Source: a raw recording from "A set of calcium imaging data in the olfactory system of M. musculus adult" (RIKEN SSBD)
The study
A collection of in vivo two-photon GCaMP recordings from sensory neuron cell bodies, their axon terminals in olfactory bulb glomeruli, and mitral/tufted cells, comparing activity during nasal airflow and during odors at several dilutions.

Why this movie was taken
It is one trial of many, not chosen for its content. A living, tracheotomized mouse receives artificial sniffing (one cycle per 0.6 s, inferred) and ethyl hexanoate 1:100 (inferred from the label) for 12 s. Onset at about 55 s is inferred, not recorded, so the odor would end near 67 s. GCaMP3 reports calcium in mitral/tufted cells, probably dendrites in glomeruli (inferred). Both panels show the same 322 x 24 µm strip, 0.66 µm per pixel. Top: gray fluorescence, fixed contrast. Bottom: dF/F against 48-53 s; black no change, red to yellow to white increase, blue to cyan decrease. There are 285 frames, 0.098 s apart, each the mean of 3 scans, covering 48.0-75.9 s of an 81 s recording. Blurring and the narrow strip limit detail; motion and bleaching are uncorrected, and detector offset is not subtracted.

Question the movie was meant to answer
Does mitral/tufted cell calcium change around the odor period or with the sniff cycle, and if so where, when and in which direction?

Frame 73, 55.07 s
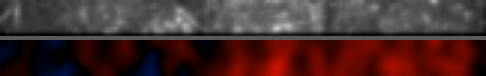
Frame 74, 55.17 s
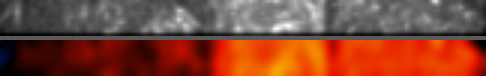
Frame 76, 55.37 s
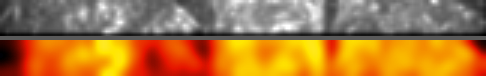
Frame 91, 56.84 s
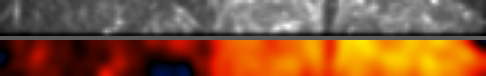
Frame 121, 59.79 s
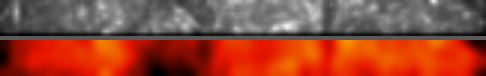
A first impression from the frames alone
First-sniff burst followed by collapse and slow return. Frames: the region is weak at 55.17 s, strong at 55.37 s, already much weaker at 55.96 s when the patch is near its maximum, almost dark at 56.74-56.84 s, then moderate at 58.32 s. Its neighbours intensify over the same sniff. Inference: it may signal odor arrival rather than odor presence. Fast feedforward inhibition recruited by the stronger glomeruli, followed by release as they weaken, would fit its later recovery; strong sensory adaptation alone would not predict recovery during constant odor.

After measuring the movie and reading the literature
One glomerulus bursts, collapses, then fluctuates slowly
During a steady, rhythmically sniffed odor, the output-cell signal of one presumed smell-processing unit jumped on the first sniff and then fell in 4 of 4 trials, within one sniff in 2 of them, and afterwards rose and fell slowly along a course that mostly differed between trials, so the 'slow return' is not a fixed part of the response.

A mouse olfactory glomerulus gathers input from one receptor type and passes it to a few mitral and tufted cells. No movie of the sensory terminals or inhibitory cells in this field was available, so what follows describes output only; the cause is untested.

Two patches pulse with each machine-paced sniff throughout the odor. A third, on the left, starts about 0.1 s later than the central one in 4 of 4 trials. In the movie examined it jumps by 81-123% on the first sniff and gets almost no new drive on the second, while its neighbours do. It slides to +18% and then settles near half of its first peak. The first reader saw this correctly. Saturation and repeated frames do not explain it, and movement is unlikely to.

The burst and a later fall occur in 4 of 4 trials; near-total loss on sniff 2 occurs in 2 of 4. Its three parts move together (0.83-0.99), as expected of one glomerulus, which is inferred.

The slow return is not stereotyped. After sniff 2, the left patch's detrended course correlates between trials in only 1 of 6 pairs (0.70; the rest -0.42 to +0.06), against 0.54-0.79 for the centre. The right patch is a weaker comparison: its repeatability is mostly a shared smooth decline. Slow surges appear in the left patch in 4 of 4 trials and in neither neighbour by the same criterion.

Several results limit this. All four trials rise about 9.4-10.6 s after onset, so timing may not be random. The centre shares the left patch's slow course in movie 1 (0.84-0.95), and other patches partly share it in movies 1 and 4. In the main movie the residual fluctuation is smallest (16% of the mean).

Release from inhibition as neighbours weaken is not supported: detrended correlations are not consistently negative. Early inhibition remains plausible, and fading sensory input is at least as plausible: PMC8059884, the nearest paper opened, shows adapting and facilitating glutamate drive that calcium follows. Abrupt change after sniff 1 is also known. What remains possibly new is single-trial variability weighted to one glomerulus.

Processing: averaging three scans and smoothing blur fast events but cannot create a burst or multi-second surges in one patch only. A narrow strip without motion correction could hide focus changes. Offset not subtracted affects percentages, not timing. The 48-75.9 s excerpt contains the whole odor. Four trials of one field cannot be generalised. The source paper could not be opened. Unaveraged imaging of axons and tufts together would locate the cause.

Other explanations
1. Afferent (glutamate) drive itself adapts and fluctuates: about 45% as main cause of the collapse. For: PMC8059884, MT calcium follows glutamate dynamics. Against: simple adaptation does not predict later surges. Untested here.
2. Feedforward or lateral inhibition as main cause of the collapse: about 35%. For: later lag, PMC12236928. Against: release not supported. Untested here.
3. Odor concentration spike or uneven sniffs: about 5% as a global cause; C and R do not dip on sniff 2. A common delivery or state effect is a live rival for the later surges: L rises about 9.4-10.6 s after onset in all four trials, L correlates at 0.70 between _2 and _4, and L follows C in _1 (0.84-0.95).
4. Motion, focus, display scaling: about 5%; not tested by registration and re-measurement.
5. Odor-independent state fluctuation: about 10%. Slow SD of L is 0.010-0.024 before, 0.045-0.122 during and 0.006-0.027 after odor; but a multiplicative change would also be small at baseline.

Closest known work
PMC8059884 (opened passages): nearest. Glutamate on MT dendrites and MT calcium over successive inhalations; onset-transient, adapting and facilitating patterns in different glomeruli for the same odor. Same: burst-then-fall beside sustained glomeruli. Differs: averages over 3-8 presentations; left as new is only the single-trial variability of one glomerulus.
PMC8578712 (opened): glutamate receptor blockers reduce adaptation. Differs: pharmacology, averaged trials.
PMC12236928 (opened): MT cells of later-activated glomeruli suppressed after a brief window. Differs: within a sniff, no slow return.
PMC4672005 (opened): MT responses change abruptly after the first sniff. Differs: units, awake.
PMC3610170 (opened): trial variability correlated across glomeruli in awake mice. Differs: here mostly larger in one patch, though partly shared in 2 of 4 trials.
PMC5890244 (opened): stereotyped early transient for the strongest ligand, diversity after. Differs: sister single cells.
PMC6397952 (opened): concentration-change responses; background.
PMC6597857 (abstract only): dynamics under artificial inhalation.

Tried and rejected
Global odor spike as cause of the collapse: C and R do not dip. Saturation and repeated frames: excluded. Motion: unlikely, not fully excluded. Recovery as release: not supported.
Withdrawn from my first version: 'timing differs on every repeat' (one pair of six correlates at 0.70); 'confined to one glomerulus' (without regressing C and R out, L correlates with C 0.84 and B 0.71 in _1, with B 0.47 and R 0.48 in _4); and R as a fully repeatable neighbour, because its 0.89-0.97 correlations were mostly shared decline (0.56-0.85 after linear, -0.43 to +0.44 after quadratic detrending; C stays at 0.54-0.79). Exponential fits to L failed in _1 and _4. Searches 12, 14, 16, 24 and 25 gave no matching report in titles and abstracts.

